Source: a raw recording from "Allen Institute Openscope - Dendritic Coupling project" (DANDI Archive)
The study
The authors image awake, head-fixed mice, free to run on a wheel, while they watch Gabor-patch sequences or natural movies, whose patterns are violated in later sessions. They ask whether coupling between apical dendrites and somata depends on how well visual input matches predictions.

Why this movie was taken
It is one excerpt of many recordings, not chosen for what it shows, with regular sequences and no violations. Female mouse 647715 (Rbp4-Cre;Camk2a-tTA;Ai93, 148 days old), primary visual cortex; GCaMP6f in layer 5 pyramidal neurons, brighter when calcium rises with activity. Two-photon, two planes recorded simultaneously: left, nominal depth 3 µm, aimed at apical dendrites; right, 346 µm, aimed at cell bodies. A bright cell can ghost at the same spot in the other panel. Blank screen 0 to 9.8 s; then, to 50.1 s, Gabor sequences ('fixed' block: four 0.3 s images, then 0.3 s blank, every 1.5 s). Running speed, averaged in 2.5 s bins, was 18 to 51 cm/s throughout. 160 frames over 50.12 s, each averaging 3 raw frames (9.5 Hz), about 0.3 s per frame, so single images are barely resolved. Motion-corrected and denoised by the authors; fixed contrast set separately per panel; scale not recorded.

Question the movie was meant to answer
How, if at all, does activity in each plane vary over time, across the blank screen and the regular Gabor sequences, and are the two planes related?

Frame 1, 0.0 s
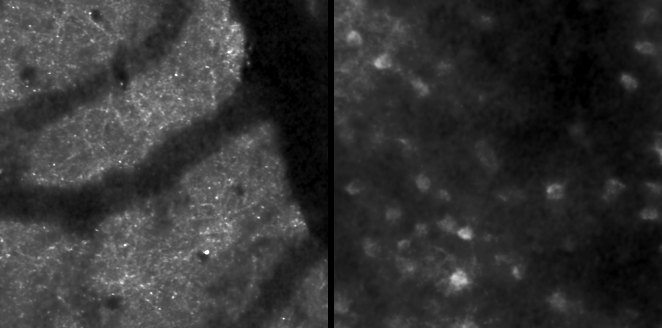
Layer 5 pyramidal neurons of visual cortex are being sampled at two ends: their somata deep down, and the apical tufts they send into layer 1. The soma sums mainly basal, feedforward-rich input and fires; the tuft receives much of the long-range feedback thought to carry predictions. In other work, back-propagating spikes and dendritic calcium spikes couple the two compartments, and the recording asks whether they vary together as a blank screen gives way to regular Gabor sequences.

In the superficial plane, GCaMP6f fills a dense mesh of thin processes and puncta, probably tuft branches, spines and cut dendrites, with some axons possible. Branching surface vessels exclude the sensor and carve the neuropil into islands. In the deep plane, scattered somata appear, several as rings because the sensor is largely kept out of the nucleus. Cells on the side beneath the widest vessel may look dim partly because blood absorbs light.

The mouse is running before a blank screen, so locomotion-related drive may already be present. A few somata stand out against many faint ones, suggesting uneven calcium, but expression and focus also differ between cells; one frame cannot separate these. No tuft can yet be assigned to a soma.

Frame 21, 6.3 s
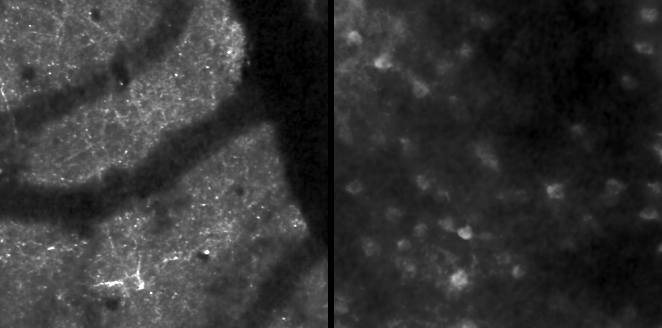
Layer 5 produces a broad layer 1 dendritic event before any pattern appears, so this activity is spontaneous or linked to running rather than evoked by Gabors. Short segments begin to brighten at 5.4 s, and by 5.7 s branches in separate vessel-bounded islands are bright together: a long process at the field edge, tips along a vessel margin and several segments in the lower islands. A forked process nearby fills one step later, by 6.0 s, and outlasts the rest, which have largely faded by 6.3 s. Such a spread within a second suggests a regenerative calcium spike in one tuft, back-propagating spikes invading it, or a few tufts driven together. The finer mesh stays steady, so most of the plane does not take part.

Deep down, a corner soma rises in two steps, peaking at 1.6 s and more strongly at 3.5 s, then decays, while two others lose their initial brightness, so part of the earlier unevenness was activity. Another soma brightens sharply at 5.7 s and is back near its resting level by 6.3 s, matching the branches in time. It lies under none of them, which argues against a ghost and makes it a candidate parent, though one coincidence cannot establish the link.

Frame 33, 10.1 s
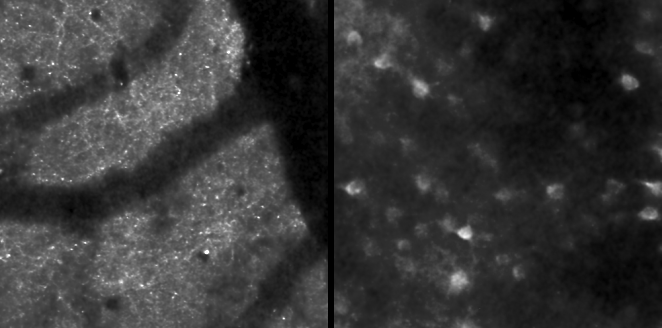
Layer 5 firing shifts here from isolated, cell-by-cell events to several somata active together as the Gabors begin. During the blank screen, the forked layer 1 process loses most of its calcium signal by 6.9 s, as expected after a brief event. The compact one of two touching somata starts to rise at 6.9 s, jumps by 7.3 s and declines over more than two seconds, probably a strong burst with some continued firing. It follows the fork by more than half a second, too late for its spikes to have caused that dendritic event. Another soma flares at 9.1 to 9.5 s, just before the first pattern.

By 10.1 s, about 0.3 s after Gabor onset, at least five scattered somata brighten while those two earlier cells dim. That timing fits a visual onset response in selected cells, perhaps those tuned to this patch. One onset cannot exclude coincidence, and mean running speed halves across the same moment, from 38 to 18 cm/s, so a behavioural change is an equally good explanation.

Layer 1 shows no widespread event, but a short curved segment in the middle island appears by 10.1 s as a tapered soma at the field edge rises. Most of the sampled branches may belong to other cells.

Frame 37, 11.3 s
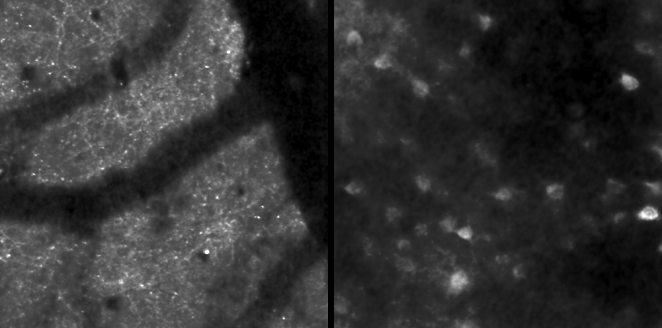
Layer 5 somata are now active in succession rather than as one group. Most of the cells that brightened near Gabor onset lose calcium over about a second, and a tapered soma at the field edge peaks at 10.4 s and fades. A distant soma beyond the vessel shadow keeps climbing to 11.0 s. The soma just below the tapered one, which had a smaller rise at 10.4 s and had started to fade, jumps again at 11.0 s and is brightest at 11.3 s. This staggering argues against one shared rise, as from a general arousal surge, though a shared onset followed by individual firing remains possible.

The stagger could mean that successive Gabors drive differently tuned cells, with the last rise falling near the sequence's end and blank. One sequence cannot separate this from spontaneous bursts; the same order must recur every 1.5 s.

In layer 1, short segments in the middle island are brightest at 10.4 s and sink back by 10.7 s, following the tapered soma in time. They lie far from that soma's position, so they are not its ghost, and could belong to its tuft or share its input. No longer branch fills, and the later somata have no visible layer 1 partner.

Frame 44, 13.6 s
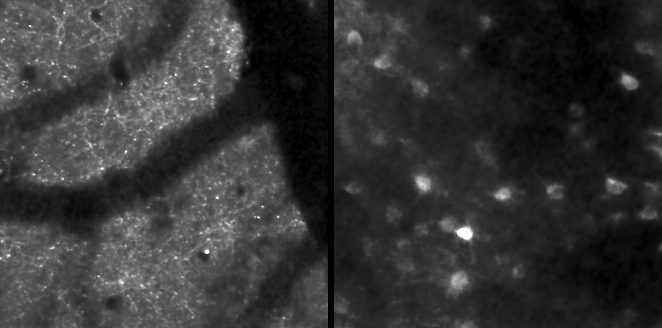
Layer 5 is quieter through the second Gabor sequence, then several somata fire close together midway through the third. The edge soma active at 11.3 s loses most of its calcium signal by 12.0 s, and of the earlier group only the distant soma beyond the vessel shadow clearly rises again, peaking at 12.3 s. Neither the group rise after first onset nor the staggered order visibly recurs, so a reliable population response to each sequence now looks less likely.

One soma begins rising at 13.2 s. By 13.6 s a compact neighbour has jumped sharply, probably with a spike burst, along with a rounded soma and at least one other, while many cells stay flat. This is about 0.8 s after sequence onset, against 0.3 s for the first group. Tuning to a later Gabor is possible, but so is shared internal or running-related drive.

In layer 1, a few thin processes within the middle island also stand out more by 13.6 s, one having begun to brighten by 13.2 s. Back-propagating spikes or common input could explain this near-coincidence, but no branch can be traced to these somata.

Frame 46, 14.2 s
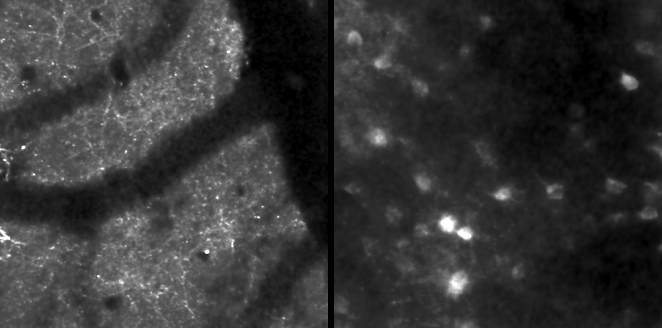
Layer 5 firing keeps spreading from cell to cell as the third sequence gives way to its brief blank, now alongside the strongest layer 1 event since the Gabors began. The compact soma is past its peak but still raised, while its touching neighbour, faint at 13.6 s, rises by 13.9 s and jumps by 14.2 s, probably with a spike burst. A more distant soma climbs over the same two steps and the lower rounded one strengthens, yet the soma above the pair is already losing calcium. Recruitment is therefore staggered again, so adjacent cells need not share a trigger.

In layer 1, the branches noted at 13.6 s fade, and a thin process in the lower island peaks at 13.9 s. Clustered branches on both sides of a vessel at the field edge start to brighten at 13.9 s and are full by 14.2 s. They may belong to one tuft undergoing a dendritic spike or invaded by back-propagating spikes. They match no active soma's position, which argues against a ghost. Their timing fits the neighbour, the distant soma and the rounded soma alike, so timing alone cannot name a parent, and common input or chance remains possible.

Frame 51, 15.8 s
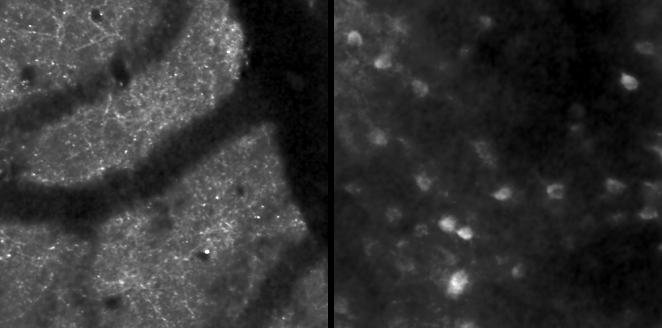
Layer 5 is mostly recovering now: the cells that burst during the third sequence clear their calcium, and the fourth sequence, from about 14.3 s, recruits no comparable new group. That again argues against a strong, reliable population response to each Gabor sequence. The larger of the touching pair dims most between 14.2 and 14.8 s, then both fade slowly and remain elevated, while the more distant soma loses over half of its excess calcium by 14.8 s and then levels off. The lower rounded soma instead climbs to a peak near 14.8 s before declining, so it probably kept spiking after its neighbours had slowed.

In layer 1, the clustered branches at the edge are still bright at 14.5 s, fall to about half by 14.8 s and are nearly lost in the neuropil by 15.1 s. Thin processes may clear calcium quickly because of their high surface-to-volume ratio, so this fits one brief dendritic event. The branches are already fading while the rounded soma is still climbing, so even though the two began to rise together, the visible branches do not simply mirror its firing, and its own tuft may be out of view.

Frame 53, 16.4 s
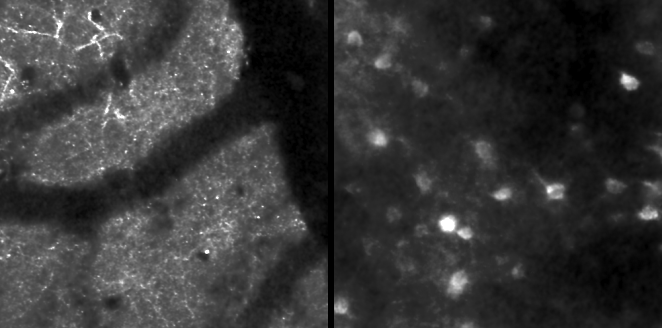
Layer 5 somata and layer 1 branches become active together again, in the clearest link between the planes since the Gabors began. The larger of the touching pair makes most of its rise by 16.1 s and brightens further by 16.4 s, probably from renewed bursting, while its compact partner shows no comparable rise. By 16.4 s several scattered somata have joined it, including one whose attached dendrite brightens too, so calcium is rising beyond that cell body.

In layer 1, several branched processes that were faint at 16.1 s fill along their lengths by 16.4 s, on both sides of a vessel. Such abrupt filling fits dendritic calcium spikes or back-propagating spikes in one or a few tufts. The steady surrounding mesh argues against tissue movement.

The first somata rise about 0.3 s into the fifth sequence and the branches about 0.6 s in, but the fourth recruited no such group, so Gabor drive remains uncertain. Shared running-related or internal input could also reach both compartments. The touching soma leads the branches by one step, whereas the dendrite-bearing soma rises in the same step as they do. The 0.3 s sampling cannot order those two, and no branch can be traced to either soma.

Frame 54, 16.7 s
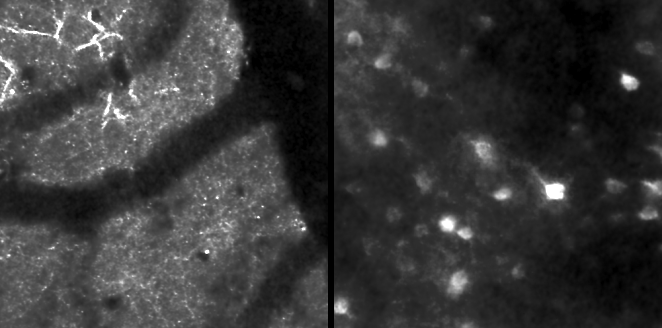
Layer 5 activity keeps building in both compartments, although a few cells have already passed their peak. The soma with the attached dendrite rises much further by 16.7 s, probably from continued burst firing; its ring filling in is at least partly display saturation, so it need not mean nuclear calcium. A larger soma nearby also brightens, along with a short process, and so do the distant soma beyond the vessel shadow, a corner soma, the tapered edge cell and the soma beside the touching pair. The brighter of that pair and two other cells are already dimming, so the cells share an episode of activity but not its exact timing.

In layer 1, the branches that lit up at 16.4 s brighten further, and short segments beside them emerge in the same islands while the distant mesh stays steady. A sustained dendritic calcium spike or repeated back-propagating spikes could do this. The dendrite-bearing soma is a good candidate parent, because it rises over the same two steps and its dendrite leans toward the active branches, but the larger soma nearby has the same time course. The link remains a guess, since the path between the planes is unseen.

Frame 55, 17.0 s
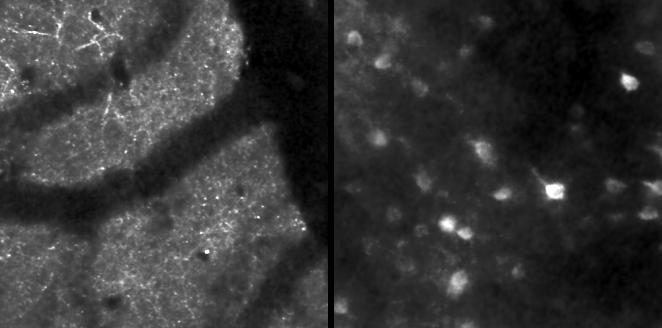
Calcium is now clearing from the layer 1 branches while the likely partner somata stay elevated, so the dendritic event ends before the somatic signal does. Branches on both sides of the vessel dim together by 17.0 s: the thicker forks remain visible but weaker, and the short side segments sink most of the way back into the steady mesh. This shared rise and fall strengthens the case for one tuft, or a few driven together, rather than unrelated local inputs.

The dendrite-bearing soma stays very bright and its dendrite is still distinct, while the larger soma nearby and the touching pair change little. Thin branches probably clear calcium faster than a bulky soma, so this mismatch does not show that the soma kept firing after the tuft stopped; display saturation could also hide a small somatic decline. The fade falls near the brief blank ending the fifth sequence, but earlier tuft events kept no fixed phase, so loss of visual drive is only one possibility.

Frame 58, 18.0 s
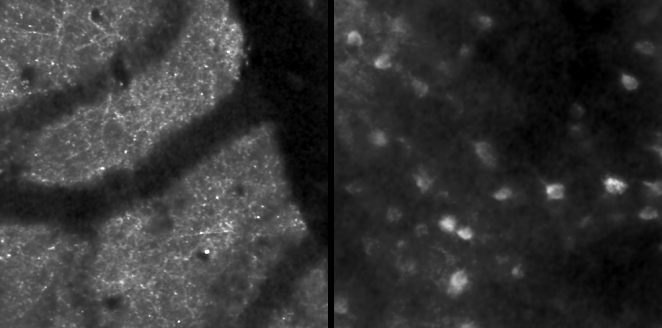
Layer 5 winds down from its shared event as a different soma takes over. The dendrite-bearing cell loses about half of its excess calcium between 17.0 and 17.3 s, then declines more slowly while its dendrite fades almost into background, so its burst has probably ended. The larger soma nearby and a distant one near the field edge also dim, whereas the touching pair and the lower rounded soma are clearing slowly. The sixth sequence, from about 17.3 s, brings no group response at onset; instead one soma, nearly flat until 17.7 s, jumps by 18.0 s, another single-cell burst.

In layer 1, the event's branches are nearly lost in the mesh by 17.3 s, well before the somatic signal has cleared, so the two fall together with the soma lagging. Separately, a thin process in the lower island becomes faintly more visible from about 17.0 s and stays so, before the new soma's jump. That order argues against spikes from that jump starting it, and the rise is small enough to be slight continuing activity or no distinct event at all.

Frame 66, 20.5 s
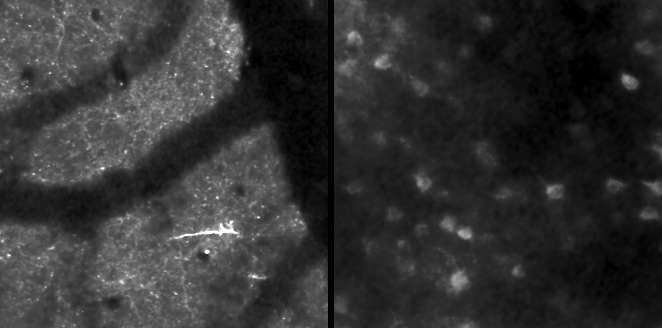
The layer 5 compartments couple only in part here: two somatic bursts coincide with small layer 1 segments, then a layer 1 dendrite fires without a matching soma. One star-shaped soma jumps by 18.3 s, stays near its peak from 18.6 to 18.9 s and clears over more than a second, probably a sustained burst, while the cell that jumped at 18.0 s fades. The tapered edge soma rises at 18.6 s and peaks at 18.9 s. In layer 1, a thin process at the edge of the upper island brightens with the star-shaped cell at 18.3 to 18.6 s, and a short segment in the middle island lights at 18.6 s with the tapered one. That segment is among those that lit with the same cell at 10.4 s, so this pairing has now recurred.

The thin process in the lower island is steady through 19.9 s, rises by 20.2 s, then by 20.5 s fills intensely with its short side twigs, joined by a separate segment nearby. Filling of the whole visible length within two steps suggests a regenerative calcium or NMDA spike, although bursting in an unseen parent remains possible. The distant soma beyond the vessel shadow peaks at 19.9 s and is falling by 20.5 s, so it is a poor match. The event straddles the start of the eighth sequence at about 20.3 s, too close to say whether Gabor onset drove it.

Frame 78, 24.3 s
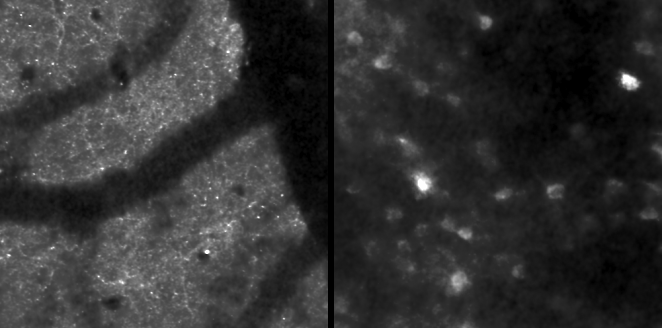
Layer 5 activity passes through a succession of brief events, and tuft and somatic firing coincide only some of the time. The lower-island dendrite loses most of its calcium by 21.1 s, consistent with a short regenerative event. By then the soma with a thin attached dendrite has brightened again, but it dims by 21.8 s; the branches it might have been linked to at 16.7 s stay dark, while a different thin process in the lower island lights at 21.4 s.

At 22.4 s, layer 1 branches on opposite sides of a vessel fill together, having begun faintly at 22.1 s, while the soma beside the touching pair jumps. The branches sink back by 23.0 s, but the soma is still raised and fades by 23.6 s. The branches probably share a tuft or a drive, and this soma is a candidate parent. Short segments in the lower island then flare at 23.3 s, one step before a distant soma jumps at 23.6 s, so that soma's visible burst did not start them.

By 24.3 s those segments are dark, while two widely separated somata have risen sharply and a smaller neighbour has brightened, probably bursting, without any obvious tuft event. These events fall at different Gabor phases, so the regular sequence alone does not explain them, and single pairings could be chance.

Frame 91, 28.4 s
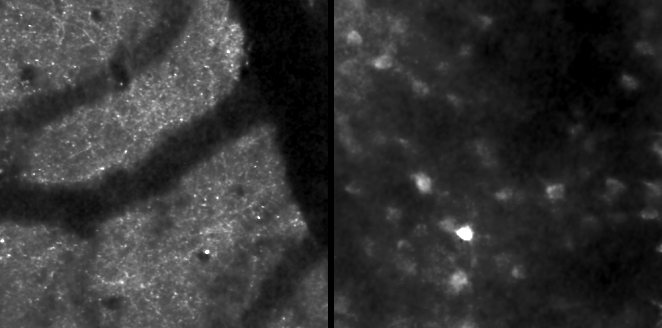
Layer 5 falls back to sparse activity, then two somata burst in turn without a clear tuft event. The two cells bright at 24.3 s lose about half or more of their excess calcium by 24.9 s, and through about 27.1 s the deep plane stays mostly flat while the Gabors continue, apart from brief flares in single small somata at 25.8 and 26.8 s. Steady visual drive alone is therefore not enough to keep the brightest cells firing strongly.

By 27.4 s the star-shaped soma of that pair has burst again, while its distant partner stays dim, so their earlier coincidence did not repeat. It shows no comparable rise in the intervening sequence, though both bursts came in the middle or late part of theirs and some phase preference remains possible. As it fades by 28.4 s, the compact one of the touching pair rises abruptly to display saturation. The partner's slight brightening may be spillover light.

In layer 1, only a few small segments stand out slightly more by 28.4 s, and no branch fills as at 20.5 s. Strong somatic firing again need not be mirrored in the sampled branches, most of which may belong to other cells.

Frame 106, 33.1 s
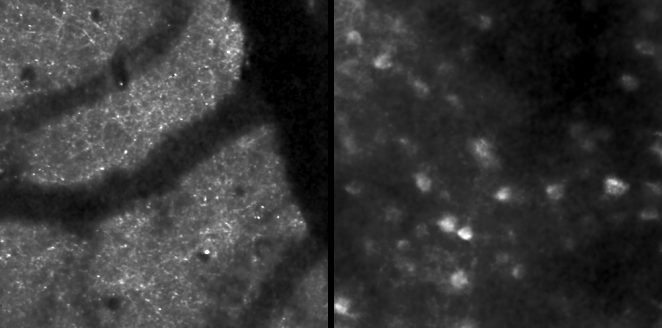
Two layer 5 neighbours now show a repeating order within the Gabor sequence, so some firing may be tied to it. After the compact cell's burst at 28.4 s, its touching partner and a soma beside the pair are brighter by 29.0 s, while the compact cell is fading. A similar order returns with a second compact-cell rise at 31.5 s, then the partner one step later at 31.8 s and the flanking soma at 32.2 s. The compact cell's rises fall about 0.6 to 0.7 s after sequence onset and its partner's about 1.0 to 1.2 s, close to the pair's timing at 13.6 and 14.2 s. Tuning to successive Gabors could explain it, but the compact cell is not bright at 29.9 s, so response is unreliable, perhaps gated by internal state.

Other somata burst singly, including one above the pair that saturates at 30.6 to 30.9 s.

In layer 1, short segments in the middle island flare at 29.0 to 29.3 s as the tapered edge soma bursts. Some of them are the ones that lit with that cell at 10.4 and 18.6 s, which makes its tuft, or input shared with it, the likeliest source. A thin process in the upper island follows at 29.9 to 30.3 s, as a distant soma bursts, and fades by 30.9 s. The pair's second round brings at most one short segment.

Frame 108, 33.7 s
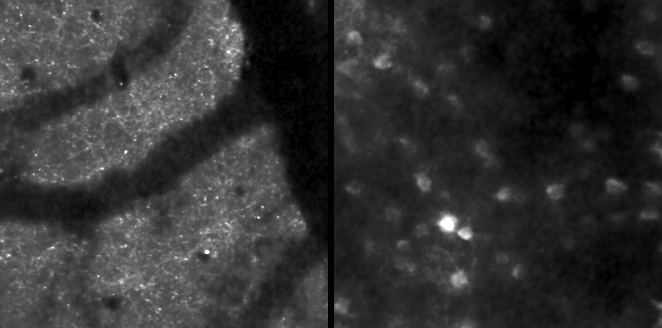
Layer 5 narrows again to one strongly firing cell, and its timing adds to the case for locking to the Gabor sequence. The larger of the touching pair rises by 33.4 s and reaches display saturation by 33.7 s, probably from a spike burst, while its compact neighbour only goes on fading from its burst in the previous sequence. The partner therefore fires here without a fresh burst from the compact cell. The rise starts about 1.1 s into the sequence, near the end of the fourth Gabor, and calcium keeps building into the blank. Tuning to that last Gabor is plausible, although shared rhythmic drive could give the same phase.

Several other somata that were bright at 33.1 s lose calcium together, including the large one with a short process. Most of that cell's drop comes within 0.6 s, so its burst had probably ended by about 33.1 s, while the rounded soma below the pair stays steady.

In layer 1, a few puncta flicker, but no branch fills with the partner's burst, so strong somatic firing again has no visible tuft counterpart.

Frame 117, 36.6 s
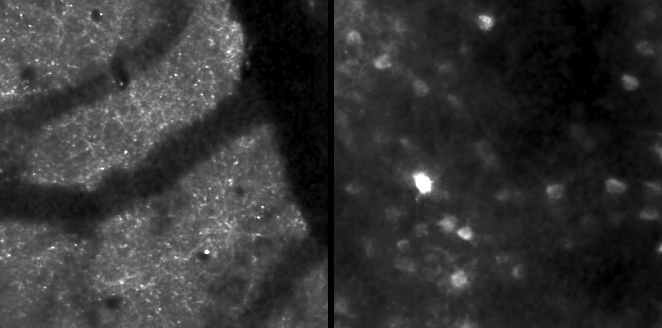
Layer 5 shows a widespread tuft event timed with one distant soma, then a soma fires hard while most sampled branches stay quiet. As the larger of the touching pair continues to clear its calcium at 34.7 s, short layer 1 segments brighten in the lower island and the distant soma beyond the vessel shadow rises.

By 35.0 s, a thick fork and several scattered segments across the lower island are intensely bright. Such a spread fits a regenerative calcium spike in one tuft, or several driven together. It is weaker by 35.3 s and mostly gone by 35.6 s, suggesting a brief event and fast clearance. The distant soma peaks at the same moment and falls alongside, so it is a candidate parent, but it has burst many times before without lighting these branches, which weakens the case. The peak comes near the end of the fourth Gabor or in the blank, before the next sequence starts, so sequence onset did not trigger it.

By 36.6 s, the soma above the pair saturates, with thin processes radiating from it, probably basal dendrites, and another distant cell jumps too. In layer 1, only a process at the edge of the upper island brightens modestly. It also lit with this soma at 18.6 s but not with its other bursts, so strong firing need not light the sampled tufts.

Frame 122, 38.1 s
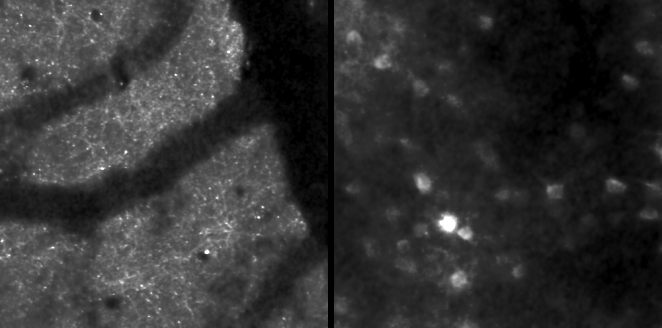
Layer 5 hands its strong firing from one cell to another, and the larger of the touching pair again fires late in the Gabor sequence. It is flat until 37.5 s, brightens by 37.8 s and reaches display saturation by 38.1 s, probably from a spike burst. That is about 1.0 to 1.3 s after sequence onset, nearly its phase at 33.4 to 33.7 s, which supports tuning to the last Gabor or a rhythmic drive. As then, its compact neighbour shows no fresh burst beforehand, so the compact cell's burst is not a necessary trigger; their ordering in other sequences probably reflects separate inputs. Skipped sequences still make the response unreliable.

The soma above the pair stays saturated at 36.9 s, then clears over about a second, its surrounding processes fading with it. A distant soma brightens modestly by 37.5 s and then eases.

In layer 1, only puncta flicker and no branch fills with the partner's burst, as at 33.7 s. Its tuft may lie outside the sampled region, or its spikes may not raise detectable calcium there.

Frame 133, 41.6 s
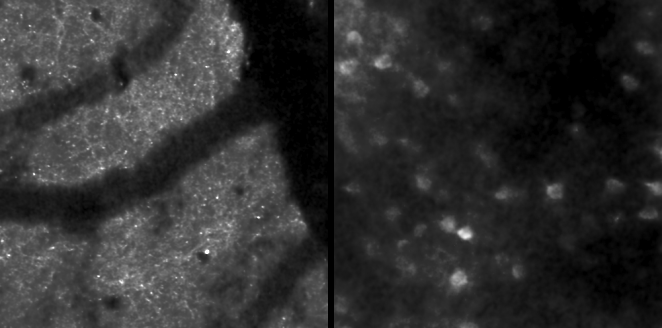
Layer 5 repeats two earlier pairings between a soma and layer 1 branches. At 38.8 s, thin segments fill in the upper and middle islands just as the soma beside the touching pair jumps. These are the branches that filled with the same soma at 22.4 s, so a shared tuft or a common drive is more likely than chance, although this soma also burst at 32.5 s without them. A segment in the lower island lights too, but it outlasts the others, peaking at 39.4 s, and has fired at other times without this soma, so it may belong to another cell.

The larger of the pair loses under half of its excess calcium by 39.4 s. Its compact partner brightens from 38.8 s and peaks at 39.1 s, about 0.8 s into the sequence and close to its phase at 13.6 and 31.5 s, then fades with a smaller second rise at 40.0 s.

The tapered edge soma flares at 39.7 to 40.0 s, late in the sequence as at 18.6 and 29.0 s. Short middle-island segments that lit with it before light again and fade with it by 40.3 s, far from its own position, so a ghost cannot explain them. Layer 1 then stays quiet through 41.6 s, even as another edge soma brightens.

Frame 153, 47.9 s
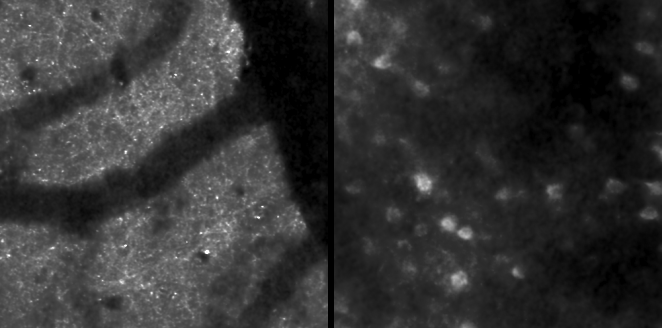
Layer 5 keeps passing activity between single cells, while layer 1 shows one more repeat of small segments tied to a soma and no broad event. The edge soma bright at 41.6 s has dimmed by 42.6 s. A small soma on that side then peaks at 43.2 s and fades, while a distant one beyond the vessel shadow jumps by 43.8 s, peaks at 44.1 s, dips and rises again at 45.4 s, probably two bursts in successive sequences.

The tapered edge soma flares at 45.7 to 46.0 s, again late in the sequence, and short middle-island segments that lit with it at 39.7 s brighten with it, then sink by 46.3 s. Repeated pairing of one soma with the same dendrites is what its tuft would show, although a second neuron driven by the same input could do this too.

The larger of the touching pair rises at 47.3 s and peaks at 47.6 s, then the soma above it bursts by 47.9 s, its fringe of short processes lighting with it. The larger cell's rise falls at the start of a sequence, unlike its usual late phase, which weakens the case for strict locking. Its compact partner declines smoothly from 41.6 s over several seconds, so slow clearance or some low-rate firing probably persists.

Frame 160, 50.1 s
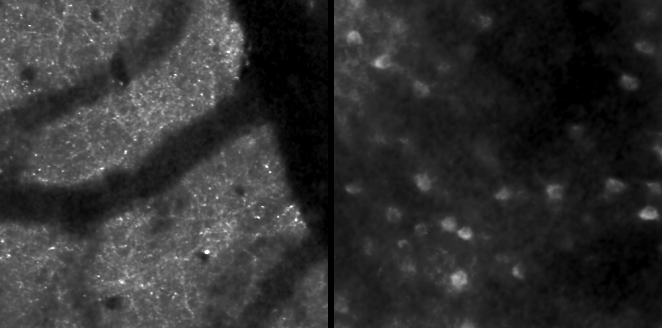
Layer 5 ends the clip as it ran through most of it, with bursts in single cells and a late layer 1 event that follows a somatic burst rather than coinciding with it. The soma above the touching pair peaks at 48.2 s and loses most of its excess calcium by 49.2 s, while a distant soma beyond the vessel shadow peaks at 48.5 s and also fades. The edge soma just below the tapered one then rises by 49.2 s and reaches saturation at 49.5 s, about 0.7 s into the sequence, as a neighbour brightens more modestly. Its jump at 11.0 s came about 1.2 s in, so its phase is not fixed.

By 50.1 s that soma is dimming, yet short segments at the nearby edge of the lower island fill with calcium. The mismatch in time argues against a ghost. They lie nearly above it, so it could be their parent, but the delay suggests separate tuft input. Across the clip, coupling is intermittent; a few soma-branch pairings recur, but no dendrite has been followed between the planes.

